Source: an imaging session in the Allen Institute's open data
# The repeating picture sets the level of a shared inhibitory pool in mouse visual cortex

One might expect the inhibitory neurons of visual cortex to work hardest when there is something to see. In this mouse most did the opposite. Nearly two thirds became more active when a picture failed to appear, and most of those stayed more active on a blank screen.

Yet these cells were far from indifferent to what was shown. Their level depended on which of eight familiar pictures was repeating, with two pictures holding it well above the rest, and cells spread across 400 µm of cortex largely agreed on which picture allowed the most activity. A small set of other inhibitory cells moved against this pool from moment to moment. After a drop of water the pool stayed low for several seconds, outlasting the pause to drink.

## The circuit and the experiment

Cortical inhibitory neurons fall into a few families. Parvalbumin cells inhibit the bodies of excitatory neurons, and somatostatin cells inhibit their dendrites. VIP cells, named for the peptide they make, mainly inhibit somatostatin cells and are inhibited by them in return. Lamp5 and Sncg cells share the upper layers with them. These relations come from other work. Here the calcium indicator jGCaMP8s was targeted to all inhibitory families, so any assignment of a cell to a family is an inference.

The subject was a female mouse, four and a half months old. Eight planes of primary visual cortex, 44 to 326 µm deep, were imaged together about 11 times a second and yielded 416 distinct cells with usable signals. Activity is given as the percentage by which fluorescence exceeded a cell's baseline, after discounting the background glow of the surrounding tissue, and differences as percentage points. Shaded bands in the figures and ± values are standard errors.

For an hour, a natural picture flashed for 0.25 s every 0.75 s. It repeated until it was replaced by another of the eight pictures used in training, and a lick within 0.75 s of the change earned water. On 143 occasions a flash was left out. Five minutes of grey screen preceded and followed the task, and a short film closed the session.

The mouse was a fast runner and an impatient player. She averaged 27 cm/s and braked to lick about every 4.5 s. She caught 94 of 138 changes (68%), but also licked at 29% of unchanged flashes once three seconds had passed since her last lick, and on 10 of 21 trials in which the scheduled change was a sham. Of her 44 misses, 26 were licks that came slightly too late. Her premature licks postponed the changes, so one picture often repeated for a long time: 17 s at the median and 159 s at most. These long runs of repeats exposed the levels described below.

## Most inhibitory cells rise when the pictures stop

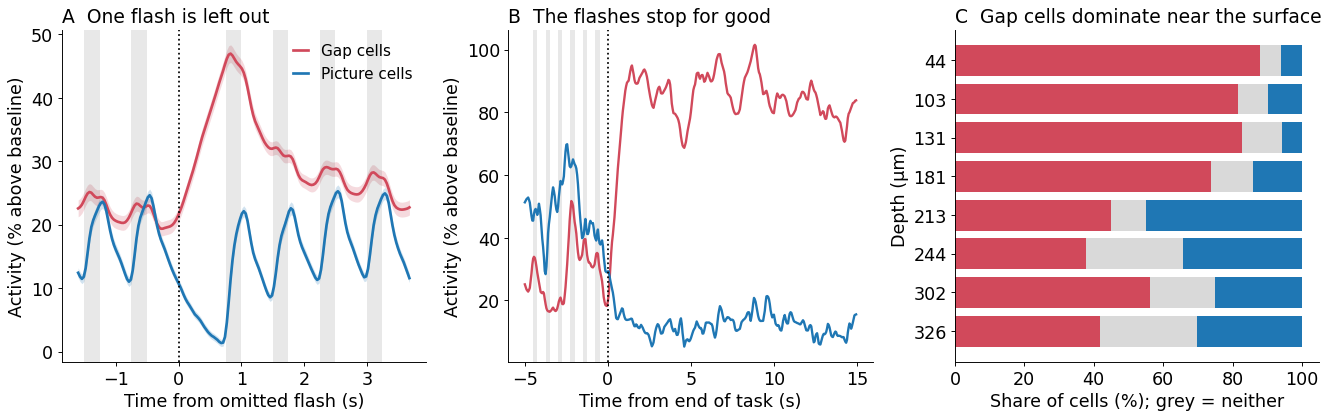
When a flash was omitted, 263 cells (63%) became more active and 89 (21%) less active. I call them gap cells and picture cells. Picture cells clearly lost their usual response to the flash, though how far they sank beyond that depends on how much background glow is discounted. The groups are two sides of a continuum, but a cell's place on it was stable: responses to alternate omissions correlated at 0.98 across cells. Gap cells made up 81% of the cells above 200 µm and 45% of those below. Picture cells made up 9% and 34%.

Gap cells began to climb shortly before every flash was due, and the flash normally cut the climb short (flashes are the grey bars in the figure). Without it they rose almost linearly from 20% to 47%, turned round only when the next picture arrived, and took about three seconds to settle. The group rose on 97% of omissions. Running speed did not change during the gap, although the rise was twice as large in a running mouse as in a nearly still one (24 against 11 points).

The rise was more than a brief signal of surprise. When the flashes ended for good, gap cells reached 92% in just over a second. They averaged 55% over the following five minutes of grey, against 24% during the task. On the grey screen before the task, 85% of gap cells were already more active than in the first minutes of flashes, compared with 7% of picture cells. A blank screen did not fix their level, however: during that first grey period they started low and climbed throughout, averaging 32%.

The likely mechanism is release from suppression. VIP cells are known to be suppressed by familiar pictures and to ramp up during omissions (Garrett et al., 2020, eLife), and electrical recordings in this task show ramps that simply continue through the missing flash (Nitzan and Buzsáki, 2025, Science Advances). Many gap cells are therefore probably VIP cells, though hardly all of so large a group. Sncg cells and some Lamp5 cells are also inhibited by visual stimuli (Bugeon et al., 2022, Nature). Because the flash rhythm never varied, a contribution from learned timing cannot be excluded.

## The repeating picture sets the level of the gap cells

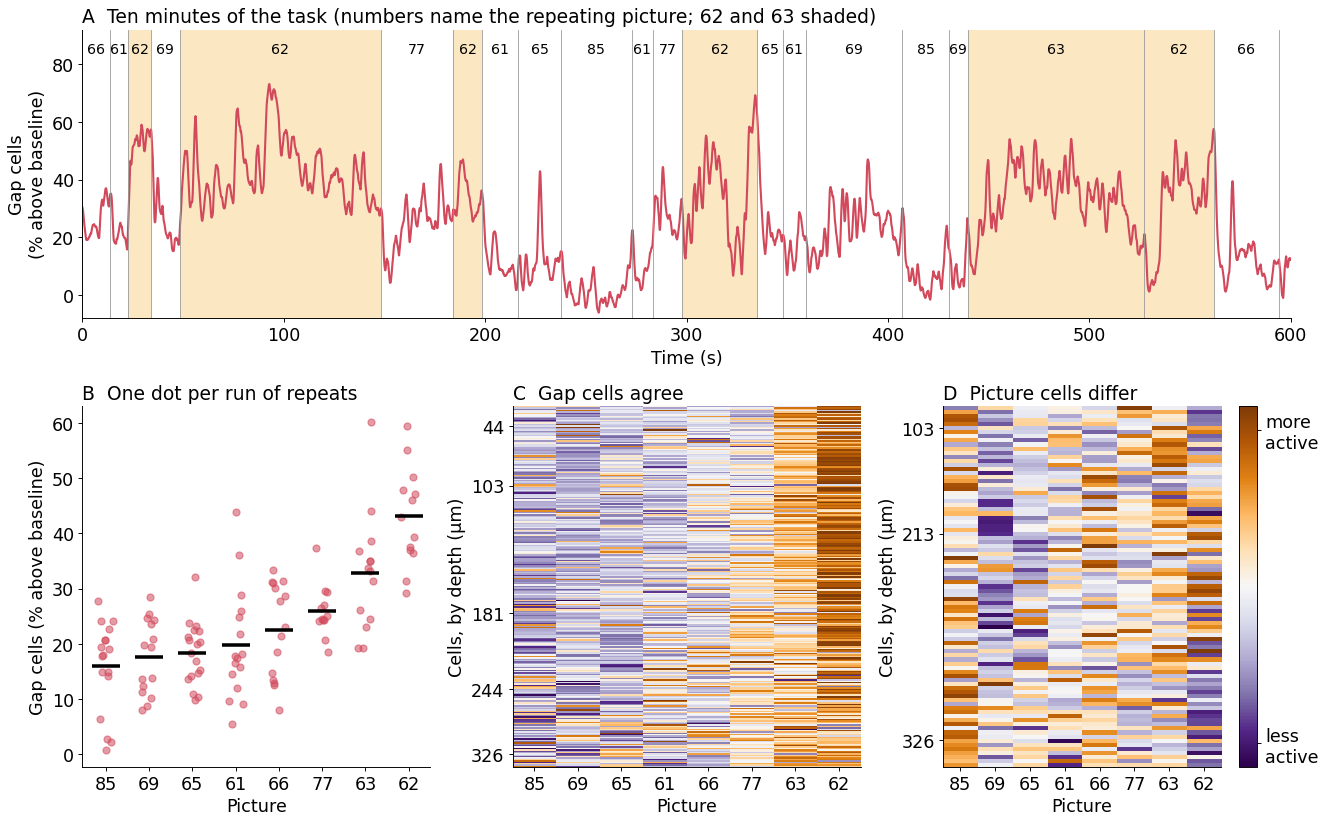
The pictures, named here by their catalogue numbers, were matched in mean brightness. Even so, once a picture had been repeating for six seconds, gap cells averaged 16% under picture 85, 33% under picture 63 and 43% under picture 62. This spread of 27 points is as large as the whole response to an omission. It also dwarfs the ripple that single flashes produced, which was about 1 to 5 points. The level persisted through the blanks between flashes, and an omission added its ramp on top without scaling with it.

Picture identity accounted for 53% of the variation in level among 120 runs of repeats, against 6% with the pictures shuffled. Pictures 62 and 63 carried most of the effect, while the five lowest lay within about 7 points of one another. The pictures kept nearly the same order in the two halves of the hour (correlation 0.92), although levels averaged about 9 points higher in the second. Running speed did not differ reliably between pictures, and the effect was undiminished after allowing for speed, licking, reward, elapsed time and tissue movement. It was about seven times larger in the cell bodies than in the surrounding tissue. In the few very long runs of repeats the low levels crept upward, but after 30 s picture 62 still held the cells at 41%, against 25% for picture 85.

The cells agreed to a striking degree. Picture 62 gave the highest level in 166 of the 263 gap cells, including 76% of those above 200 µm, where an even split would give one in eight. Picture cells were far more varied, and no picture was the favourite of more than 29% of them.

My guess is that picture 62 suppresses gap cells least, or even excites them, because it puts little contrast in the part of the visual field that this patch of cortex serves. VIP cells favour weak stimuli and somatostatin cells strong ones (Millman et al., 2020, eLife). In keeping with this, 16 of the 25 deepest picture cells were least active under picture 62. But only about a quarter of the shallower ones were, and picture cells as a whole did not mirror the gap cells (correlation −0.26 across the eight pictures), so total visual drive is an incomplete explanation. The pictures themselves were not available to test the idea.

## The pool is wide, and tightest near the surface

Gap cells also fluctuated together for reasons that pictures, rewards and movement did not explain. These leftover fluctuations correlated at 0.24 in the average pair of gap cells, against 0.13 between picture cells and 0.07 between the groups.

Sideways distance mattered little. The correlation between gap cells was 0.26 within 50 µm and still 0.21 beyond 300 µm. The similarity of their picture preferences did not fall at all (0.43 and 0.42). Pairs in different planes showed the same shallow sideways decline, so light spilling between neighbours is an unlikely cause.

Depth mattered more. Gap cells above 200 µm correlated with one another at 0.30. The deeper ones were loosely attached to this pool and formed no tight pool of their own: they correlated at 0.19 with the upper cells and only 0.18 among themselves. This contrast, like that between gap cells and picture cells, shrinks if less of the background glow is discounted.

The pattern suggests an input that spreads across the whole patch and acts most strongly near the surface, such as widely branching inhibitory axons or a neuromodulator tied to arousal, for which no pupil record was available. The unity has limits, however. During the film, picture cells resembled one another more than gap cells did (0.47 against 0.23). Which group looks uniform depends partly on what is being shown.

## A few picture cells oppose the pool

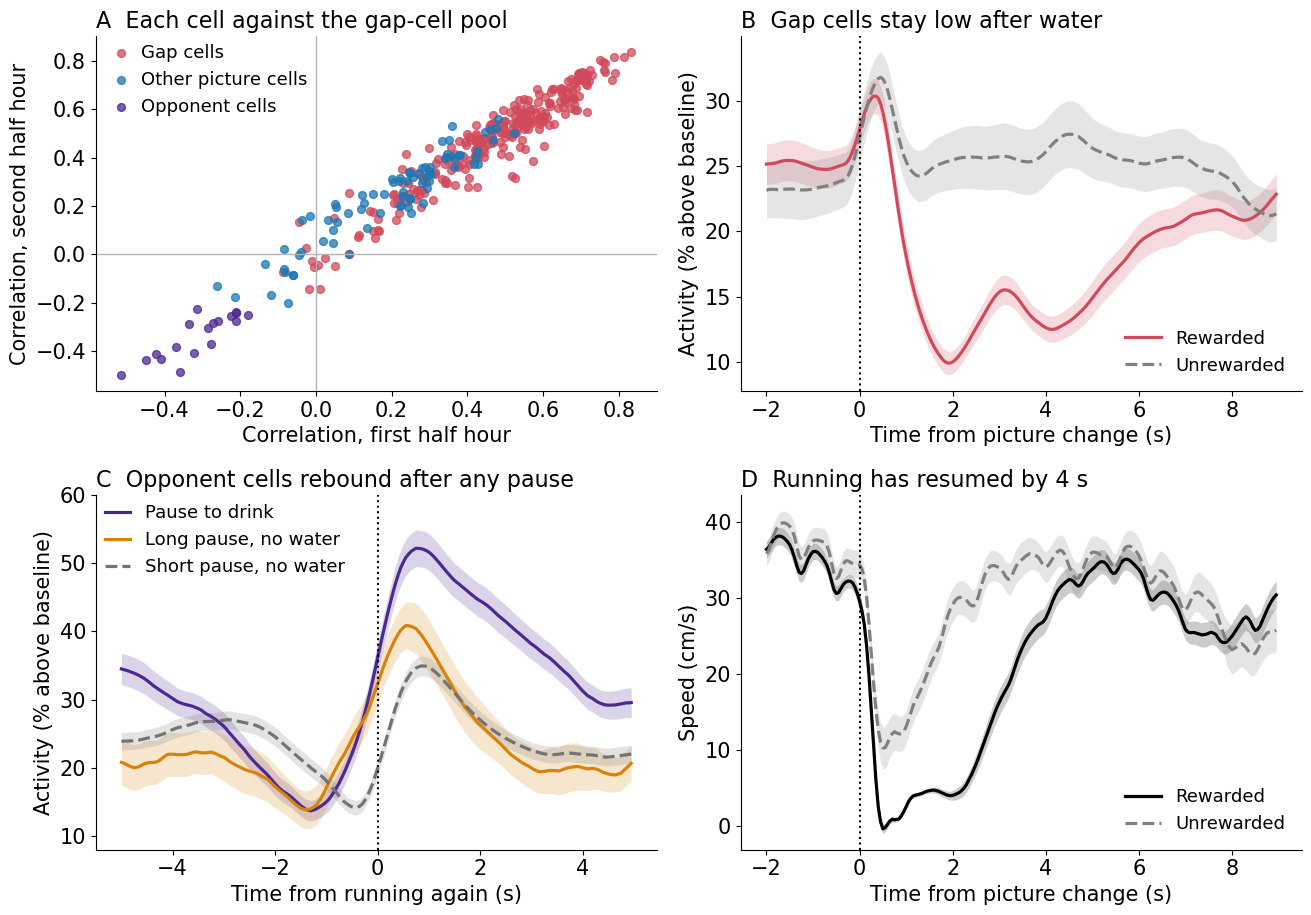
If gap cells and picture cells simply inhibited each other, their leftover fluctuations should be opposed. Mostly they were not: the typical picture cell rose and fell weakly with the superficial gap cells. But at the far end of a continuum, 18 cells, 4% of the population, moved against them with correlations below −0.2 (panel A). All 18 were picture cells, and they were scattered over seven of the eight planes. I call them opponent cells.

The opposition was stable during the task. Cells picked out in the first half hour all remained negative in the second, when their joint activity correlated with the pool at −0.55. It was much weaker on the grey screen. Its strength also depends on discounting the background glow, which itself follows the pool: nearly all 18 stayed negative with only half of that glow removed, and 11 with none removed.

Opponent cells also shared a taste in pictures. Sixteen of them preferred picture 85 or picture 66, under which the group averaged 58% and 47%, against 15–24% for the other six.

They are plausible somatostatin cells, engaged in mutual inhibition with VIP cells. The other picture cells may include parvalbumin cells that follow local excitation. Both labels are guesses. Nor can opponent cells alone set the gap cells' levels, since several pictures that barely drove them still kept the pool low.

## A change of picture briefly excites gap cells and picture cells alike

Although a repeating picture held gap cells down, a new one first pushed them up. Between 30 and 180 ms after a change they rose by 7.7 points, against 3.7 for the preceding repeat. The extra response was positive on average for all eight incoming pictures. Ordinary picture cells gained as well (9.0 against 5.0 points). Overall, 52% of cells responded more to the change and 1% less. Opponent cells were the exception, with no net early gain (7.7 against 8.1).

This burst came before most of the braking and well before the typical rewarded lick at 0.56 s. It was no larger for changes the mouse caught than for those she missed, though most misses were merely late licks. It probably reflects a volley from excitatory neurons that have not adapted to the new picture. On that reading, gap cells receive quick excitation followed by slower suppression, and a fresh picture briefly tips the sum in favour of excitation.

## After water, the pool stays low for longer than the mouse drinks

After a rewarded change, gap cells fell from 25% to 12% within two to three seconds, while after an unrewarded change they stayed near 25% (panel B of the figure above, smoothed over one flash cycle). In all, 69% of gap cells fell reliably after reward. The mouse stood still to drink, but judging by her pauses at other times, stopping accounts for only about 5 of these 13 points.

The fall also outlasted the pause. At four to five seconds she was running again, at 31 cm/s against 35 cm/s after unrewarded changes (panel D), yet gap cells were still 13 points lower. A deficit of 7.4 ± 2.5 points remained after allowing for current and recent speed, the picture and tissue movement, and an uncertain 5 ± 3 after also allowing for the whole pause and the starting level. Rewarded trials also fell below those with a late lick, on which she braked and licked after a change but got nothing. The pool recovered by about seven to eight seconds.

At the same four to five seconds the opponent cells, which had also dipped during drinking, stood at 44%, against 28% without reward. Much of this was a rebound that needed no water, for they overshot after other pauses too as she set off again (panel C). A second after running resumed they were 10 points above their earlier level following short unrewarded pauses, 16 ± 5 following long ones and 20 ± 3 following a drink, after which the rebound also faded more slowly. Other picture cells showed no overshoot after reward.

The fall in gap cells was unexpected, because reward activates most VIP cells across the cortex of mice learning an auditory task (Szadai et al., 2022, eLife). Here a practised, running animal showed mainly the reverse. One possibility is that gap cells depend on a drive related to arousal or to seeking water, which lapses once water is obtained. A slow after-effect of the long pause and its licking is another. Unrewarded pauses left little trace in gap cells, but they were also shorter, so this session cannot fully separate the two.

## Before a lick, the legs say more than these cells

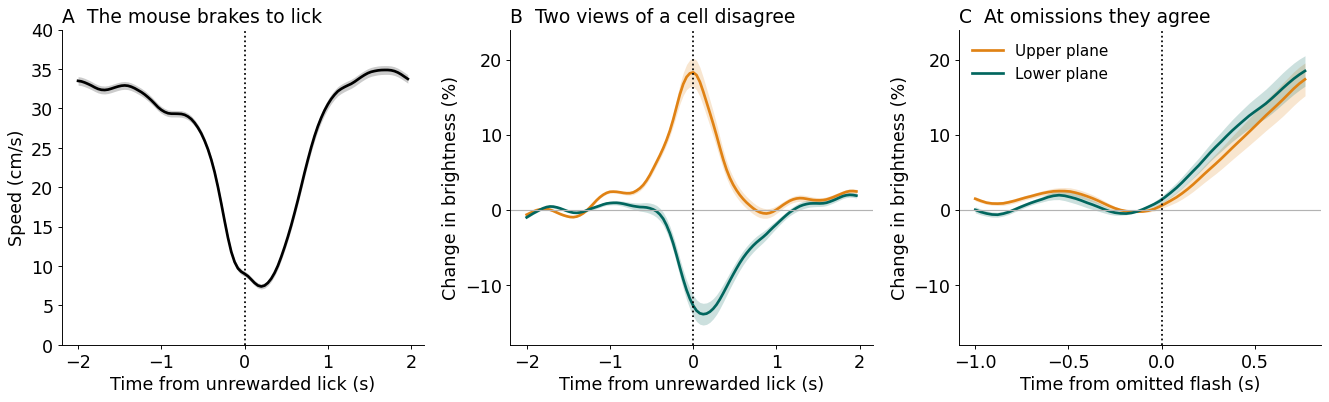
At first sight the cortex seemed full of action signals. Around unrewarded licks, 40% of cells brightened and 49% dimmed. However, about 30 cell bodies could be recognised in two neighbouring planes by their position and shared activity, and in every one of the 31 pairs of views the upper view brightened while the lower one dimmed (medians of +13% and −8%). A neuron cannot fire more and less at once. The tissue was shifting vertically each time the mouse braked, so the apparent split into lick-excited and lick-suppressed cells cannot be trusted.

The same cells show no such conflict for the earlier findings, although the way they were matched favours agreement. Their two views agreed on omission responses (correlation 0.93) and on picture preferences (0.97), and the late dip after reward remained when the views were averaged.

Little was left that foretold action. Just before an unchanged flash that drew a lick, gap cells were 1.7 points more active than before one that did not. But the mouse was already running 5 cm/s slower, and with movement allowed for, the difference shrank to a chance-level 0.6 points. Movement, picture and timing together correctly ranked a lick flash above a no-lick flash about 74% of the time on held-out trials, and adding gap cells brought no improvement. Their level before a real change did not distinguish hits from misses either.

## What this suggests about the circuit

In this one mouse, the upper layers of visual cortex held a large, loosely unified pool of inhibitory cells whose level depended on which picture had been repeating, rose when pictures stopped, and fell after water. If the pool mainly inhibits other inhibitory cells, as VIP cells do, it could raise the sensitivity of the cortex when input is weak and lower it when input is strong. That function is a conjecture, since no excitatory cells were recorded and no connections were tested. What the session does show is that two equally bright, familiar pictures can leave the same patch of cortex in very different inhibitory states for tens of seconds.

